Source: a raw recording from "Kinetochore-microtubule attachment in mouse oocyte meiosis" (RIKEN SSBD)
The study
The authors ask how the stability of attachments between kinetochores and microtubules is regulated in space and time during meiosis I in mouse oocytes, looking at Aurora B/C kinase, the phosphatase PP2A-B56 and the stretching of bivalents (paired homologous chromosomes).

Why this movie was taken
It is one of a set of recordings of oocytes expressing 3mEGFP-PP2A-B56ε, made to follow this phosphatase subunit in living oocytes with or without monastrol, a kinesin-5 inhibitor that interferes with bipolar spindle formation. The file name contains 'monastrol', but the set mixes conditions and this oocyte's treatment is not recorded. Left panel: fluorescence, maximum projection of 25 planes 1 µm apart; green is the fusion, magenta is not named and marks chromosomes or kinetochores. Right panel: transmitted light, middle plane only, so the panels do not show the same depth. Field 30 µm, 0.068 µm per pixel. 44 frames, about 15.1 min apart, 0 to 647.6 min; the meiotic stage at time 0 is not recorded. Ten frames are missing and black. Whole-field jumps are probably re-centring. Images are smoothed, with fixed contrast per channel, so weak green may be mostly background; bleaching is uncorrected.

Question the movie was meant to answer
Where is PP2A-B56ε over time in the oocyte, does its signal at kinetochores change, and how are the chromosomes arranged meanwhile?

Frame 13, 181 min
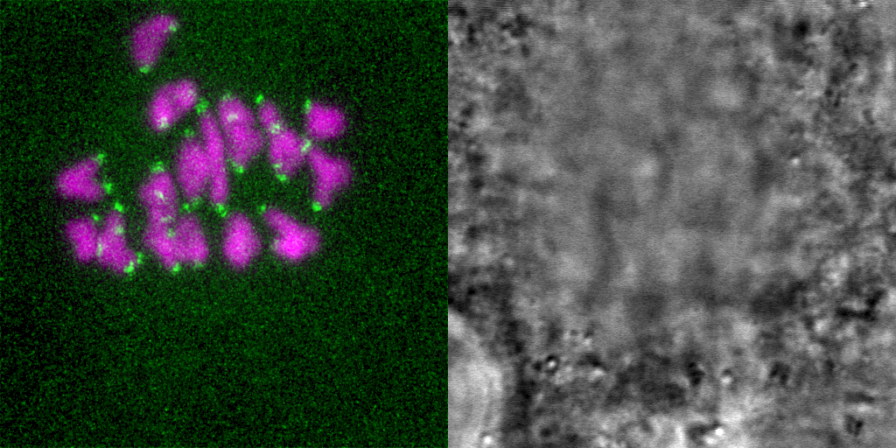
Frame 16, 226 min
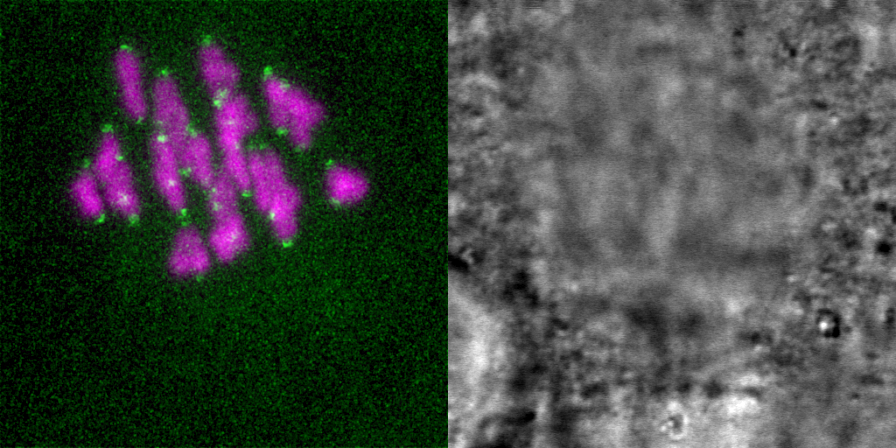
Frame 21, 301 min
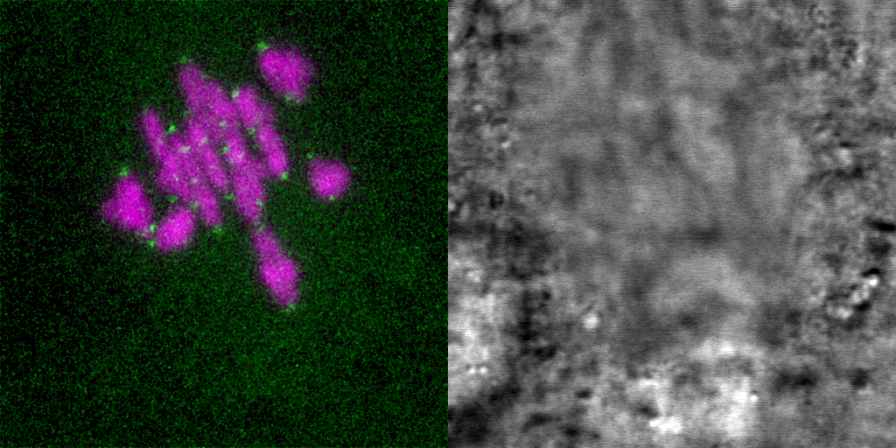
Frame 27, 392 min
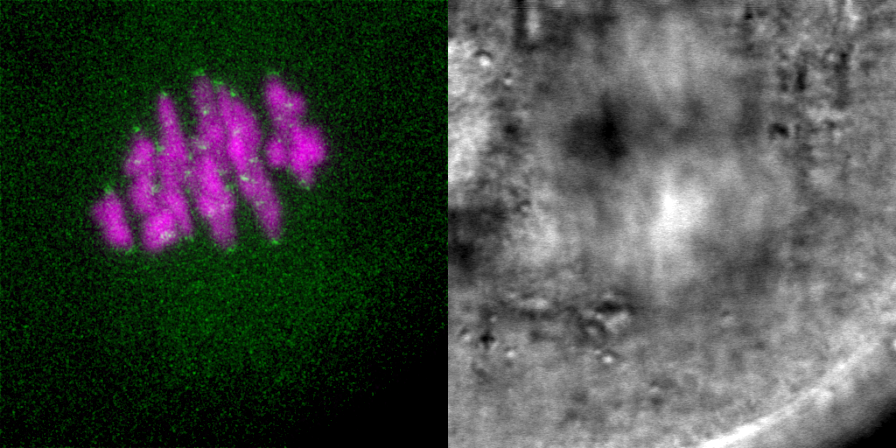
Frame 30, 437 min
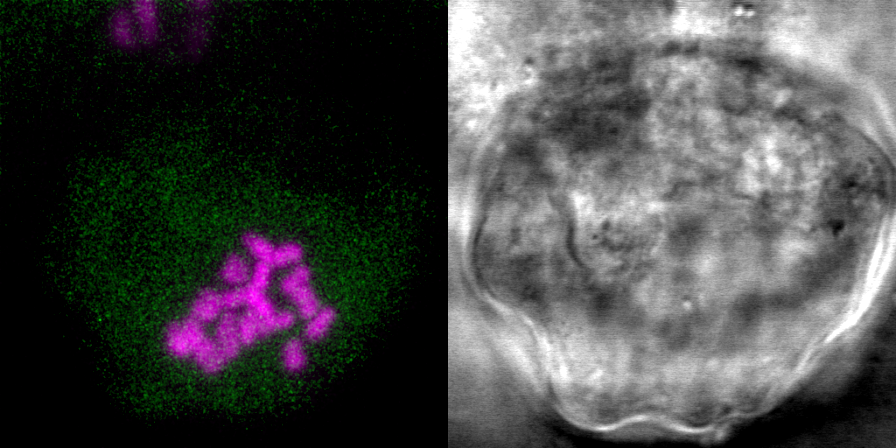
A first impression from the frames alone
B56ε foci step down after most bivalents have stretched, then level off, and rounded bivalents are not visibly different. Frames and notes: focus contrast falls by about a quarter between 226 and 286-301 min while nearby cytoplasm barely dims, then stays nearly level through congression. Unstretched side bivalents show no clearly stronger foci. Known: B56 opposes Aurora B/C, and its recruitment through BubR1 can fall as attachments mature. Inference: the drop looks like a change across the whole cell or spindle, with time or checkpoint state, rather than a response of each bivalent to its own stretch. In companion oocytes foci kept brightening, so bleaching need not cause a decline. Depth and overlap in the denser plate remain confounders.

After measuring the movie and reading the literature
Kinetochore spots fade early in one egg cell
In one mouse egg cell, green spots at the chromosomes' attachment sites were near their brightest in the first hour after the nucleus was seen to be gone and later roughly halved, whereas in three egg cells filed under the same label they brightened slowly for five to six hours; why this cell differs, and whether the fading depends on chromosome stretching, could not be tested.

First, what is missing. The cause of the fading is untested. There is no raw 3D stack, centromere marker, BubR1 signal or treatment record, and the stretch comparison lacks a sensitivity control. One cell shows the pattern; three same-label companions do not, and only one of those is bipolar and divides.

Mouse oocytes stabilise kinetochore-microtubule attachments late in meiosis I. The source abstract ascribes this to PP2A-B56 accumulating progressively, regardless of bivalent stretching. The first reader saw dimming here after most bivalents had stretched, then levelling.

The dimming is present. Foci lose about 30% from frame 16 to 21, with cytoplasm nearly level and magenta unchanged. Off-chromosome peaks stay near 0.10 in 8 of 8 frames tested. The decline is gradual rather than a step: two missing frames sharpen its look, and it starts well before frame 16. Its exact start is uncertain because early peaks are clipped. Until frame 17 cytoplasm fades in parallel, so bleaching may explain that portion.

Does each bivalent respond to its own stretch? I cannot tell firmly. Pooled over 203 segments, round and long bivalents are similar, but single frames point in opposite directions (-0.62 in frame 21, +0.52 in frame 20). One isolated round bivalent ends dimmer, with large frame-to-frame scatter. A spindle-wide fall is likelier, about 65%.

The companions change the reading. Thirty minutes after the first frame without a nucleus, this cell's foci are at 97% of their own peak; in three of three companions they are at 17-24%, which is background, and peak after five to six hours. Clipping and separate contrast prevent comparison of absolute levels, but not of rise times. Main foci also lie beyond the chromatin mask more often (20-57% against 0-20%). Against a clean contrast, the bipolar companion L8 also falls by 19% before anaphase, and strong chromatin green occurs in only one companion.

Early loading and later decline is the published course of Mad1 in mouse oocytes (PMC5665484), though this cell falls sooner and stops near half. My best guess, about 50%, is that the protein, its expression or the condition is not equivalent here. Genuine B56e in an outer pool remains possible (about 25%), as does bleaching (about 15%). Nothing proves mislabelling.

Maximum projection could hide overlap and merge sisters, and with 1 um planes could alter peak height and width; display clipping and black frames shape the apparent plateau and step. They are unlikely to create foci that are present hours earlier than in companions, but could contribute to the later 30% fall.

Independence from stretch is already the paper's claim, and the falling course is known for checkpoint proteins. What is left is one unverified cell. The deciding checks are its injection record, raw stacks and more bipolar cells with a centromere marker.

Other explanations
1. Genuine B56e in an outer, BubR1-bound pool that is partly lost as attachments mature (about 25%). For: the label; outer position; L8's late 19% fall. Against: slow rise in 3 of 3 companions and in the abstract. BubR1 was not imaged.
2. Bleaching or depletion of the soluble pool as the whole cause (about 15%). For: parallel cytoplasm fall to f17. Against: f17-20 foci -21% with cytoplasm -7%; f17-21 foci -23% with cytoplasm +9%; magenta flat; foci level for about 105 min afterwards. Spindle movement also changes the cytoplasm value, so this is not exclusion.
3. Depth, focus or z-sampling as the whole cause (about 5-10%). For: shrinking focus width; compaction; move to the cortex; green can scatter more than red. Against: constant magenta; peripheral foci dim too. Needs raw stacks.
4. Each bivalent responds to its own stretch. For: f21 rho -0.62, round/long 1.27. Against: opposite signs in f20, f24, f25, f28; pooled about 0; one round bivalent dims. Not excluded.
5. Monastrol versus control. Treatment is unrecorded. L14 and L15 differ in spindle form and may differ by drug. L8 is bipolar yet rises, so bipolarity alone does not explain main (one cell).

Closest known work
Nearest: PMC5665484 (opened). Mad1-2GFP in mouse oocytes loads soon after breakdown, is maximal to about 3 h and declines at 3-7 h. Same: early loading, later decline. Differs: different protein; here the fall begins earlier and levels near half. Left as new: one cell labelled B56e with an early-peak time course, label unverified.
PMC7072534 (opened): review of Yoshida 2015. Same: independence from tension. Differs: accumulation, not loss.
PMC7363986 (opened): restates Yoshida 2015, and that Mad2 is on kinetochores at 2-4 h and gone by 6 h. Differs: no B56 imaging in the passages read.
PMC12214816 (opened): same laboratory; phospho-NDC80-T567 high in prometaphase, lower in metaphase, consistent with PP2A-B56. Differs: a substrate, not B56.
PMC5347135 (opened): BUB1/BUBR1 at human oocyte kinetochores from prometaphase I. Differs: human, fixed.
PMC7253481, PMC5770883 (opened): no B56 time course in the passages read.
PMC6398977 (not opened, abstract only): B56 isoforms at centromere or kinetochore in mitosis.

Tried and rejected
- Single step: rejected against a ramp.
- Exponential decline: worse by about 11 AICc, but clipping of early peaks could create the plateau, so this does not dispose of bleaching.
- Per-bivalent correlation: signs unstable, crowded plate poorly divided, no injected-effect control; kept only as a weak null.
- A check returned nothing. A check stopped early, its null column (0.24-0.54) conflicts with checks, and its round-bivalent lookup does not match the picture; none of it is used as support. Its integrated focus values (26.3 f8, 22.9 f10, 22.2 f13, 17.2 f16, 11.2 f21) fall from f8, which argues against a real plateau.
- Focus/cytoplasm ratio after f21: confounded by the spindle nearing the cortex and by an unknown black level.
- Saturation: up to 260 clipped pixels per frame early (f6), 47 at f13, 16 or fewer in f14-28.
- First anaphase frame (f30): 2-4 peaks on chromosomes, no more than the 6 off them; one frame, after a 30 min gap. In f37-38 peaks again exceed the ring (52 v 18, 36 v 6); at f44 hardly (25 v 16).
- Hidden metadata: PNG files only.

